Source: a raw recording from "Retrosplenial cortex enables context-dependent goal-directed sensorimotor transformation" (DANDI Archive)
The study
Thirsty head-fixed mice learn to lick for water within 1 s of a 3 ms deflection of one whisker, but only while one of two background noises plays (alternating every 20 trials). Licking after a 10 ms tone is always rewarded. The authors ask how context changes cortical activity from sensation to movement.

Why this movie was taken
It is one of many sessions, not chosen for its content. Awake mouse PB177; left dorsal cortex imaged through the cleared skull. jRGECO1a (mouse line inferred): brighter means more neuronal population calcium, but blood volume also alters brightness; no haemodynamic, motion or bleaching correction was applied here. One dF/F panel, -3.2% (black) to +8.6% (white), minus each pixel's 25th percentile. Anterior right, lateral up, midline along the bottom; top right corner is outside the brain. 200 frames, 0-29.85 s, each averaging 15 raw frames (0.15 s), smoothed; single cells not resolved. Pixels 27.8 µm. Pink noise (whisker not rewarded); whisker deflections at 2.9, 12.9 and 21.1 s, no lick response to any; other movements not listed. Approximate positions (% from left, top): whisker S1 (36,42), whisker S2 (34,26), auditory (26,18), tongue/jaw S1 (61,41), tongue/jaw M1 (74,52), anterolateral motor (80,66), whisker M1/M2 (70,81), retrosplenial (43,90).

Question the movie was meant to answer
Where and when, if at all, does cortical brightness change around whisker deflections in the unrewarded context, and at other times?

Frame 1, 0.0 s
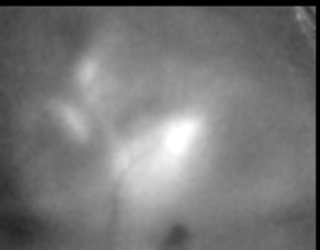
The dorsal cortex of this awake mouse is a sheet of connected sensory and motor maps, and jRGECO1a reports their pooled neuronal calcium, with blood volume mixed in. From other work, a whisker deflection drives brainstem and thalamic neurons that excite whisker S1, then S2 and whisker motor cortex. If the mouse decides to lick, activity also builds in the tongue/jaw and anterolateral motor areas. Here pink noise signals that whisker deflection earns nothing, so the test is how far the evoked activity travels when the mouse withholds licking.

The cortex is already active 2.9 s before the first deflection. The strongest activity lies medial and anterior to whisker S1 and posteromedial to tongue/jaw S1, with a broad tail running posteriorly and medially. This is probably forelimb S1 with adjoining hindlimb and trunk cortex, so a limb or postural movement could explain it, though none is listed and spontaneous activity is possible. Weaker foci sit between the auditory area and S2, and posterior to whisker S1, perhaps in higher visual cortex. Whisker S1, tongue/jaw M1 and anterolateral motor cortex are much quieter. A pial vessel crosses the active tail as a thin dark line, a reminder that blood also shapes this signal.

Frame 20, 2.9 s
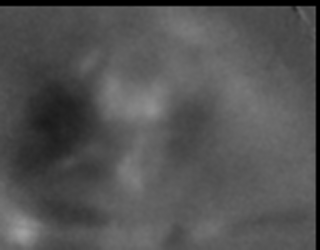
Limb and trunk somatosensory cortex fires in separate bouts that precede the whisker stimulus. The first burst collapses within 0.5 s, and probable face S1 leads briefly at 0.8 s. By 1.4–1.5 s a larger limb burst fills the same territory, now strongest in its posteromedial part (probably hindlimb or trunk S1), then fades over about a second. Brain-edge contrast is sharp during both bouts, which suggests brain motion, so successive limb or postural movements are likely, although spontaneous bursts remain possible. Such rapid rises and falls fit calcium better than blood volume alone.

Whisker S1 and the cortex just anterior to it become active at 2.7 s, before the deflection. The modest activity spanning them at 2.9 s is already fading, so it looks like ongoing activity or whisking rather than the start of an evoked response. Limb cortex is quiet apart from a weak posteromedial patch, tongue/jaw S1 is losing signal, and whisker motor cortex shows no distinct focus. Posterior cortex, probably visual, has dimmed well below its surroundings, through reduced firing, increased blood volume, or both.

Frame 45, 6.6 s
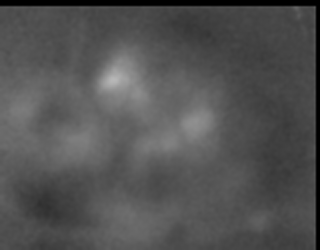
Whisker S1 probably answers the deflection, briefly and locally. At 3.0 s, in the first full 0.15 s average after touch, activity narrows from the cortex anterior to whisker S1 onto a compact focus at whisker S1 that extends toward S2, while neighbouring cortex dims. In other mice a single-whisker deflection also evokes focal responses in whisker S1 and S2 [PMC8285666]. By 3.5 s the focus has faded, with no distinct whisker motor focus. Because nearby cortex was active before touch, a chance shift of ongoing activity remains possible.

Tongue/jaw S1, dim at 3.0 s, is active by 3.3–3.5 s and spills toward tongue/jaw M1, though no lick response was recorded. The same orofacial territory fires again about 1.6 and 2.5 s after the deflection, so the first burst could be ongoing mouth or face movement rather than a whisker-driven lick signal. Between these bursts, whisker and probable visual cortex fall below baseline near 3.8 s and limb/trunk cortex has a short bout near 4.1 s.

At 6.5 s a stronger burst spans face S1 and tongue/jaw S1. By 6.6 s it has shrunk to the lateral edge of whisker S1, toward S2, with weaker foci medial to tongue/jaw S1 and in limb cortex, while medial posterior cortex is dim. With no deflection, whisking, self-touch or spontaneous activity probably drives this.

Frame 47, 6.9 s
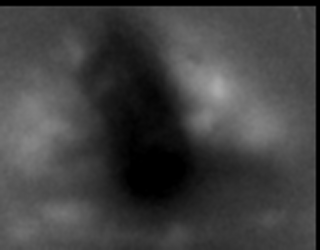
The somatosensory cortex abruptly falls quiet while the orofacial territory switches on, with no deflection to drive either. By 6.8 s signal drops in limb/trunk cortex, in a strip anterior to whisker S1 and near tongue/jaw M1, while the lateral whisker S1 focus still lingers. By 6.9 s the dimming has spread posterolaterally across whisker S1 and S2, extinguishing that focus, and is deepest in probable hindlimb/trunk S1, at or below the display floor.

Over the same 0.15 s, activity rises around tongue/jaw S1, most strongly just anterolateral to it, and near tongue/jaw M1. Posterior, probably visual, cortex has also recovered. This could be a mouth or face movement, with suppression of neighbouring maps, or a spontaneous shift in cortical state. Falling below baseline suggests that ongoing firing was withdrawn. Blood volume usually changes more slowly, so it probably contributes less, although uncorrected brain motion could add to such a fast change.

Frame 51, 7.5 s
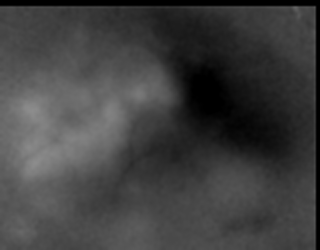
The quiet phase spreads forward, from limb and whisker cortex into the orofacial maps that had just been active, while firing returns behind it. By 7.0 s the orofacial burst has mostly collapsed, leaving a focus between whisker S1 and tongue/jaw S1. As whisker S1 brightens at 7.2 s, dimming links limb cortex to tongue/jaw M1. By 7.4 s it fills tongue/jaw S1 and M1 at or below the display floor, then contracts around tongue/jaw S1 by 7.5 s.

Whisker S1 and posterior, probably visual, cortex are now active, with the active edge reaching cortex anterior to whisker S1; retrosplenial cortex brightens only briefly. No deflection drives this, and whisker motor cortex shows no distinct focus.

This posterior-to-anterior order favours a travelling pause in firing, probably a spontaneous state fluctuation, over mouth movement simply suppressing its neighbours. A movement sequence remains possible. Blood volume would rarely reverse this fast, though it may deepen the dimming.

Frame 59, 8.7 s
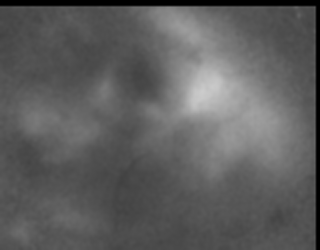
Whisker S1 fires its strongest burst so far, 4.8 s before the next deflection, out of a renewed deep pause, and activity then appears in frontal and orofacial cortex. At 7.7 s a focus forms just anterior to whisker S1, but at 7.8 s it collapses as signal drops together across whisker, limb and mouth cortex, with the mouth maps at the display floor and probable visual cortex still active. By 8.0 s activity returns at the anterolateral side of whisker S1 while visual and medial posterior cortex dim briefly, and at 8.1 s the burst reaches the display ceiling. It largely decays within 0.15 s, too fast for blood volume alone.

From 8.1 to 8.3 s a second focus grows just anterolateral to the listed whisker motor site, then shifts toward anterolateral motor cortex by 8.6 s. Tongue/jaw S1, silent until about 8.2 s, rebounds, and by 8.7 s it leads a band reaching tongue/jaw M1.

This sensory-to-motor order resembles the expected touch-to-lick route, yet no deflection drives it. Whisking or self-touch followed by mouth movement could explain it, as could a spontaneous wave following the pause. The near-simultaneous drop at 7.8 s shows that not every pause travels, and order alone does not show that whisker S1 drove the later areas.

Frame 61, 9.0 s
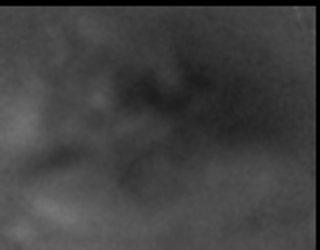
The orofacial burst ends abruptly, and a second pause in firing crosses the cortex from limb/trunk S1 toward the mouth maps. At 8.9 s tongue/jaw S1 and M1 have lost most of their activity, while probable hindlimb/trunk S1 and adjoining medial posterior cortex drop sharply. By 9.0 s most of that territory has recovered, and the deepest dimming now spans cortex anterior to whisker S1, tongue/jaw S1 and tongue/jaw M1. Whisker S1 itself dims less, and no distinct focus appears at the whisker motor site.

Visual cortex, probably, brightens at 8.9 s and then fades, while medial posterior cortex rebounds.

The same limb-to-mouth order occurred about 2 s earlier, again without a deflection, which strengthens the case for a recurring, spontaneous withdrawal of firing, though repeated movements could also do this. Because jRGECO1a itself decays over hundreds of milliseconds, such rapid falls may also include uncorrected brain motion or blood-volume changes.

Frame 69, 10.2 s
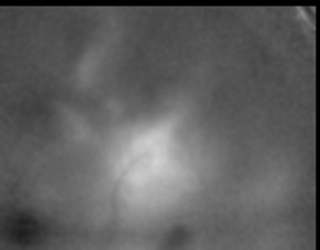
Paired drops in firing give way to a strong limb/trunk burst 2.7 s before the next deflection. At 9.2 s and 9.6 s, visual cortex (probably) and the tongue/jaw S1–M1 territory dim together to near the display floor, partly recovering at 9.4 s. The dips spare the cortex between them: activity appears anterolateral to whisker S1, then at whisker S1 and probable forelimb S1. This near-simultaneous dimming weakens my earlier picture of a single limb-to-mouth wave and fits recurrent, state-like fluctuations better.

By 9.8 s visual cortex has recovered while the orofacial maps still lag. Limb and medial posterior cortex then brighten broadly at 10.1 s, and by 10.2 s activity concentrates in limb/trunk S1, the territory of the opening bursts. Stronger contrast at the brain's edge from 10.1 s suggests brain motion, so a body or limb movement is likely, but motion may also distort brightness, including the dark patches near the midline. Whisker S1 and whisker motor cortex stay comparatively weak.

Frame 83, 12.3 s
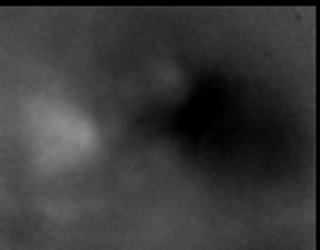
Limb/trunk S1 fires its strongest burst since the one at 1.5 s, hitting the display ceiling at 10.5 s, then activity shifts into face cortex. By 10.9 s a second focus shares the lead just anterolateral to whisker S1, probably face or anterior whisker S1, and by 11.3 s it dominates as the limb burst fades. At 11.6 s it too has collapsed, leaving an anterolateral band that reaches cortex beside tongue/jaw M1. Limb movement followed by facial movement is plausible, since edge contrast suggesting brain motion accompanies the peak and weakens afterward, but spontaneous spread remains possible.

A pause follows. Medial posterior cortex, toward retrosplenial, dims from 11.7 s and is lowest at 12.0 s while probable visual cortex is active. By 12.3 s the medial cortex has recovered and tongue/jaw S1–M1 is at or near the display floor. This medial-to-mouth order partly revives the travelling pause I had doubted, although visual cortex now stays active. The deflection, 0.6 s away, may therefore meet an uneven, fluctuating baseline.

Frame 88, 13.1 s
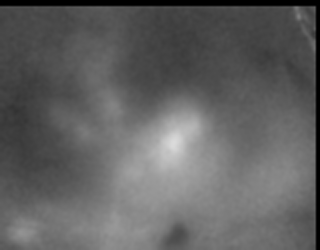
Whisker S1 forms a compact focus at the second deflection, but limb cortex quickly dominates. At 12.9 s that focus stands out exactly at the whisker site, as one did at 3.0 s just after the first deflection, which strengthens the case for a brief evoked response. A weaker focus was already there at 12.6 s, however, so ongoing activity could still contribute.

By 13.1 s the focus no longer stands out. Probable forelimb S1, already rising at 12.9 s, now fires strongly, reaching toward tongue/jaw S1 within broader medial and frontal brightening. Whisker motor cortex shares that diffuse rise without its own focus and loses it within 0.15 s. Sharper brain-edge contrast suggests motion, so a startle-like or ongoing limb movement is likely, though motion may also alter the brightness. With no lick recorded, this need not be a lick command.

Beforehand, tongue/jaw S1 partly recovered at 12.4 s, then dimmed deeply again at 12.8 s. Its recovery by 13.1 s, as probable visual cortex dims, shows how strongly the baseline was shifting.

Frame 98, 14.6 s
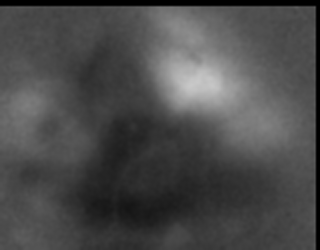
Activity leaves limb cortex and moves through face cortex into the orofacial maps, repeating the sequence seen at 10.5–11.6 s, when no deflection occurred. By 13.3 s the forelimb burst has collapsed; by 13.5 s a weak arc links limb S1 to cortex anterolateral to whisker S1. At 13.8 s activity is strongest around the lateral edge of whisker S1 and in probable face S1 anterior to it, then fades at 14.1 s. This rise, 0.9 s after touch, is too late for the first sensory volley and fits whisking or facial movement better. Fading brain-edge contrast suggests the body movement is ending.

At 14.3 s a stronger burst spans face cortex to just anterior to tongue/jaw M1, and by 14.6 s it centres lateral to tongue/jaw S1. It falls outside the 1 s response window, so a late lick or other mouth movement is possible, as is spontaneous activity. Meanwhile whisker S1, limb/trunk S1 and medial cortex toward whisker motor cortex dim sharply, another broad pause that spares the active mouth maps.

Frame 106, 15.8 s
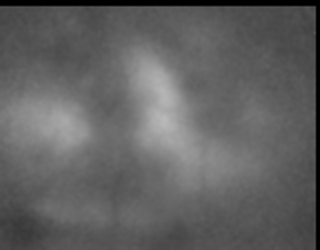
Another pause ends in a whisker-to-frontal burst, 2.7 s after the last deflection. The mouth burst persists at 14.7 s but is gone by 15.0 s, when tongue/jaw S1 and M1 drop well below baseline. Limb cortex had begun dimming by 14.6 s, although both territories are near their lowest at 15.0 s, so the limb-to-mouth order recurs only in part. At 15.2 s whisker S1's medial edge is silenced too, sparing a weak strip of probable forelimb S1. Mouth maps recover first, by 15.3 s, unlike the pause near 7 s, when whisker S1 recovered ahead of them.

By 15.6 s neurons anterolateral to whisker S1 fire strongly, with foci in probable visual cortex and just anterolateral to the whisker motor site. By 15.8 s the somatosensory activity has shifted into probable face and forelimb S1, linking with weaker frontal activity. This resembles the stimulus-free sequence near 8 s, so whisking or a rebound after the pause fits better than a delayed touch response. Visual cortex stays active through most of this, so the pause is not cortex-wide.

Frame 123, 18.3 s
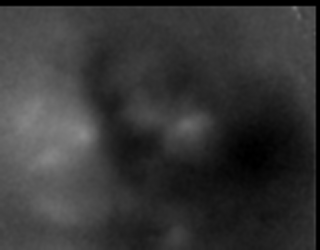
Face and whisker cortex fires a long burst, then somatosensory and frontal cortex falls into a broad pause, nearly 3 s before the last deflection. At 16.2 s activity is concentrated in probable face S1, anterior to whisker S1, while cortex near tongue/jaw M1 dims. By 16.6 s the peak has moved to just lateral to tongue/jaw S1, and tongue/jaw M1 has joined in. It is back nearer whisker S1 by 17.1 s, with another focus toward S2. This back-and-forth fits repeated whisking or facial movement better than a single forward wave, though spontaneous activity remains possible.

By 17.4 s only modest foci remain, and by 17.9 s dimming surrounds face S1 and covers medial frontal cortex. Face and mouth cortex fires once more at 18.0–18.2 s, then collapses within 0.15 s. By 18.3 s the dimming includes whisker S1 and is deepest between tongue/jaw M1 and anterolateral motor cortex, while probable visual cortex stays active and a small focus persists medial to tongue/jaw S1. So sudden a collapse fits withdrawn firing or brain motion, since edge contrast rises slightly, better than blood volume. The medial frontal dimming builds more slowly from about 17.6 s, so blood may contribute there.

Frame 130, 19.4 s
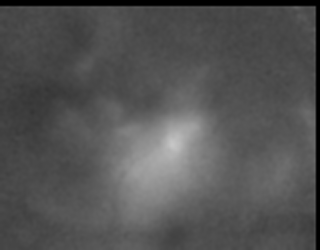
The pause near 18.3 s reverses, returns deeper and gives way to a mouth-then-limb sequence, all before the last deflection. At 18.5 s activity links anterior whisker S1 to tongue/jaw S1 as frontal cortex recovers. By 18.6 s face S1, tongue/jaw S1 and tongue/jaw M1 have dropped to the display floor, sparing probable visual cortex and a patch of hindlimb/trunk S1. Reversal within 0.15 s again fits withdrawn firing or brain motion better than blood volume.

By 18.9 s cortex lateral to tongue/jaw S1 and tongue/jaw M1 rebound, while whisker and forelimb S1 stay dim. Activity then moves medially through tongue/jaw S1 at 19.1 s, with a weaker focus near anterolateral motor cortex. By 19.4 s it concentrates in probable forelimb S1, with a hindlimb/trunk tail.

This reverses the earlier limb-to-face order, so no fixed route links these maps. Mouth movement followed by limb movement is plausible, but brain-edge contrast does not sharpen with the limb burst, leaving spontaneous activity equally possible.

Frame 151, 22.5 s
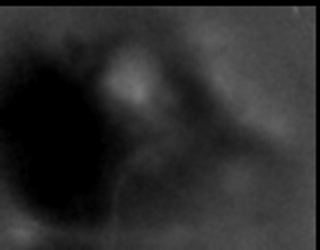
Limb S1 hands activity to face and frontolateral cortex, whisker S1 then forms a brief focus after the last deflection, and posterior cortex undergoes its most extensive dimming so far. The limb burst resurges to the display ceiling at 20.1 s with sharper brain-edge contrast, so a limb or postural movement is likely. By 20.4 s it shares the lead with probable face S1 and an anterolateral band, and by 21.0 s that band dominates, reaching cortex lateral to tongue/jaw M1.

In the first full average after touch, at 21.2 s, whisker S1 rises by about 3% to a focus spreading anterior to it, with a smaller rise at S2. A whisker S1 focus has now accompanied all three deflections, so a brief evoked response is probable. No whisker motor focus follows, and by 21.5 s only modest activity remains in probable visual cortex and at the whisker S1–S2 border.

By 21.9 s neurons anterolateral to tongue/jaw S1 fire while whisker S1 dims, perhaps with mouth movement. Face and whisker cortex fires at 22.2 s, mouth maps drop at 22.4 s, and at 22.5 s probable visual cortex falls to the display floor within 0.15 s, leaving a focus anterolateral to whisker S1. Withdrawn firing fits so sudden a loss better than blood volume.

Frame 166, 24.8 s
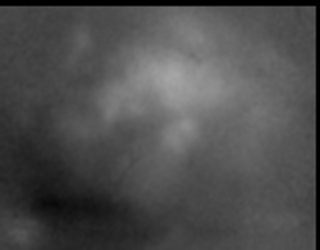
Mouth cortex fires a strong burst while firing is withdrawn from whisker S1, 2.2 s after the last deflection and outside the response window. At 22.7 s probable visual cortex has rebounded abruptly and medial cortex brightens broadly, which further argues against blood volume as the main cause of the 22.5 s dimming. Visual cortex then dims again at 22.8 s, and at 23.1 s it and whisker S1 approach the display floor together. At 23.3 s activity peaks just anterolateral to tongue/jaw S1 and extends toward tongue/jaw M1 while whisker S1 stays dim.

By 23.6 s the burst is gone, and visual cortex and the anterolateral side of whisker S1 both reach the floor. At 23.7 s visual cortex has largely recovered, so the dimming lingers anterolateral to whisker S1 but shows no clear forward travel. Whisker and mouth maps were similarly opposed near 6.9 and 14.6 s, which suggests a recurring pattern, perhaps mouth movement or a spontaneous state change, rather than a touch response.

Whisker S1 then recovers, but visual cortex dims again, compactly, at 24.0–24.3 s. Foci appear in probable face and forelimb S1 at 24.3 s, and by 24.8 s face S1 activity spreads toward whisker and tongue/jaw S1 while medial posterior cortex dims. Facial or limb movement is plausible.

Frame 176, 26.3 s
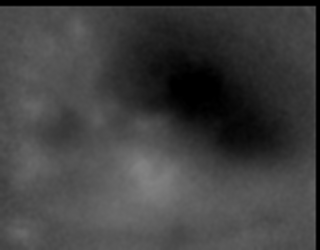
Face and mouth cortex trade their strongest bursts so far, about 4 s after the last deflection, then fall silent. At 25.1 s activity spans anterior whisker S1 to cortex anterolateral to tongue/jaw S1, and at 25.2 s it contracts to face S1. At 25.4 s the lead jumps to tongue/jaw S1, which reaches the display ceiling and extends toward tongue/jaw M1 while whisker S1 is quiet. By 25.5 s face S1 is back at the ceiling. Such fast alternation fits repeated facial and mouth movements, though no lick is listed and spontaneous firing remains possible.

During that last surge, probable visual and limb/trunk cortex drop sharply. By 25.8 s visual cortex has largely recovered and activity shifts toward tongue/jaw S1; by 25.9 s the burst is gone, leaving a compact dim patch posterior to whisker S1. Tongue/jaw S1 and M1 then fall steeply at 26.1 s and reach the display floor by 26.3 s while limb cortex rebounds. Posterior cortex dims before the mouth maps here, but by about 0.8 s and while they are still firing, so this is weak evidence for one travelling pause. Blood inflow after such strong bursts could deepen the final dimming, though its steep onset favours withdrawn firing.

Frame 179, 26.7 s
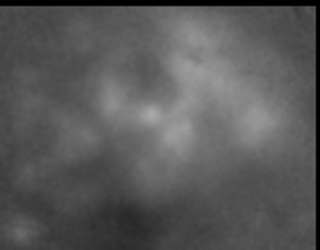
Firing returns from back to front after the pause, with whisker cortex reactivating before the mouth maps, 5.5 s after the last deflection. At 26.4 s the tongue/jaw dimming shrinks while the limb focus fades. By 26.6 s neurons at whisker S1's lateral edge lead an arc through cortex anterior to it, while medial posterior cortex near retrosplenial drops sharply. By 26.7 s activity has broken into foci at whisker S1, just anterior to it and in probable forelimb S1, and a new band runs from lateral to tongue/jaw S1 to just anterior to tongue/jaw M1.

This resembles the whisker-to-mouth rebound after the 7 s pause, so spontaneous reactivation, or whisking followed by mouth movement, fits better than touch. The arc spares cortex anterolateral to whisker S1, near the earlier burst, perhaps from lingering suppression or blood inflow. Brain-edge contrast stays at its quiet level, unlike during the limb bursts, so large brain motion is unlikely to explain these changes.

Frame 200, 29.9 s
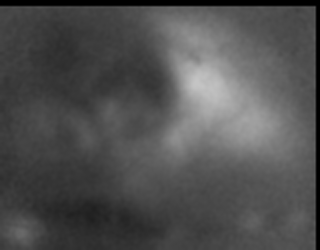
Whisker, face and mouth cortex repeat their alternation more than 5 s after the last deflection, ending in a strong mouth burst. At 27.3 s a ring of activity forms from the S2 border round the medial edge of whisker S1 to face S1, while medial posterior cortex dims. Face S1 leads by 27.8 s. Forelimb S1 then dims, and the dimming spreads anterolaterally into tongue/jaw S1 at 28.2 s and deepens moderately, toward tongue/jaw M1, by 28.8 s, while probable visual cortex stays active.

Cortex just anterior to whisker S1 fires strongly at 29.0–29.4 s, with a weaker band behind anterolateral motor cortex. By 29.9 s that focus is gone and neurons anterolateral to tongue/jaw S1 dominate, reaching just anterior to tongue/jaw M1, much as at 8.7 and 25.4 s. Whisking then mouth movement, or spontaneous rebound, could explain this.

Across the recording, a compact whisker S1 focus appeared within about 0.3 s of each deflection and no whisker motor focus followed. Similar foci also formed without touch, for example at 9.6 and 14.0 s, and larger whisker and mouth bursts needed no deflection. A small evoked response is therefore probable, but three uncorrected trials cannot measure it reliably.

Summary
The dorsal cortex is a sheet of linked body maps, and jRGECO1a reports their pooled neuronal calcium, mixed here with blood volume and brain motion. Although the mouse licked to no deflection, its cortex was rarely quiet.

Probable limb/trunk S1 fired in bouts (0.0, 1.5, 10.5, 13.1 and 20.1 s), each with sharper brain-edge contrast, so limb or postural movement is likely. Activity often then passed to face and orofacial cortex (10.5–11.6, 13.1–14.6 and 20.1–21.0 s). Whisker or face cortex fired without touch near 8.1, 15.6–17.1, 25.5 and 29.4 s, and mouth cortex near 8.7, 23.3, 25.4 (the strongest) and 29.9 s.

Between bursts, signal fell in broad pauses, sometimes to the display floor. Some reached the mouth maps last (7.0–7.4 and 8.9–9.2 s), but others struck several maps together (7.8, 18.6 and 23.6 s). The most extensive, at 22.5 s, filled probable visual cortex. Many reversed within 0.3 s, which favours changing firing over blood volume. A calcium-insensitive tdTomato mouse in the same task showed changes above 2% within 0.15 s about six times less often.

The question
Partly answered. Brightness changed most at times without touch, but a small, local whisker response is probable. A compact focus at whisker S1, with smaller changes toward S2, followed or accompanied each deflection (3.0, 12.9 and 21.2 s). No other alignment of the three event times in this clip gave a stronger mean focus at this site, and limb, mouth, visual and whisker motor sites showed no such match. In other mice a whisker deflection also excites whisker S1 and S2 focally, a response absent with tdTomato [PMC8285666].

The case is not closed. Cortex near whisker S1 was active before the first touch, a weaker focus preceded the second, and similar foci appeared without touch.

No distinct whisker motor focus followed any deflection; that site shared only a 0.15 s diffuse rise at 13.1 s, with limb activity and probable motion. In a rewarded-context recording from this mouse, whisker motor signal climbed by 4–6% within about 0.6 s of all four deflections. Each of those trials also had a lick, so context and movement cannot be separated. Tongue/jaw S1 was active 0.6 s after the first deflection without a lick, but similar activity occurred without touch.

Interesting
1. Pauses in different maps cluster in time but keep no fixed order. Limb, visual or medial posterior dips fell within 0.5 s before 11 of 15 mouth dips, and within 0.5 s after just as many. Shared arousal or movement state could produce this, with occasional travelling pauses. I am fairly sure of the clustering and unsure of the cause. Haemodynamic and motion correction, pupil tracking and electrodes in limb, whisker and mouth cortex would test this.

2. Mouth bursts at 8.7, 25.4 and 29.9 s share nearly the same map (spatial correlation 0.88–0.89), so this may be one recurring movement or network state. Competition with whisker cortex is less certain: whisker S1 and mouth signals oppose each other only after the whole-cortex signal is removed (correlation -0.3), and face and mouth cortex usually rise together. Face video, or silencing one map while recording the other, would separate these.

3. Posterior cortex dimmed most extensively at 22.5 s, 1.4 s after touch. It fell and recovered within about 0.15 s each way, so delayed blood inflow is unlikely; withdrawn firing or an uncorrected artefact fits better. My confidence in any link to touch is low, since probable visual cortex dimmed at other times too. Trial-averaged reflectance imaging with spike recording, including no-stimulus trials, would test this.

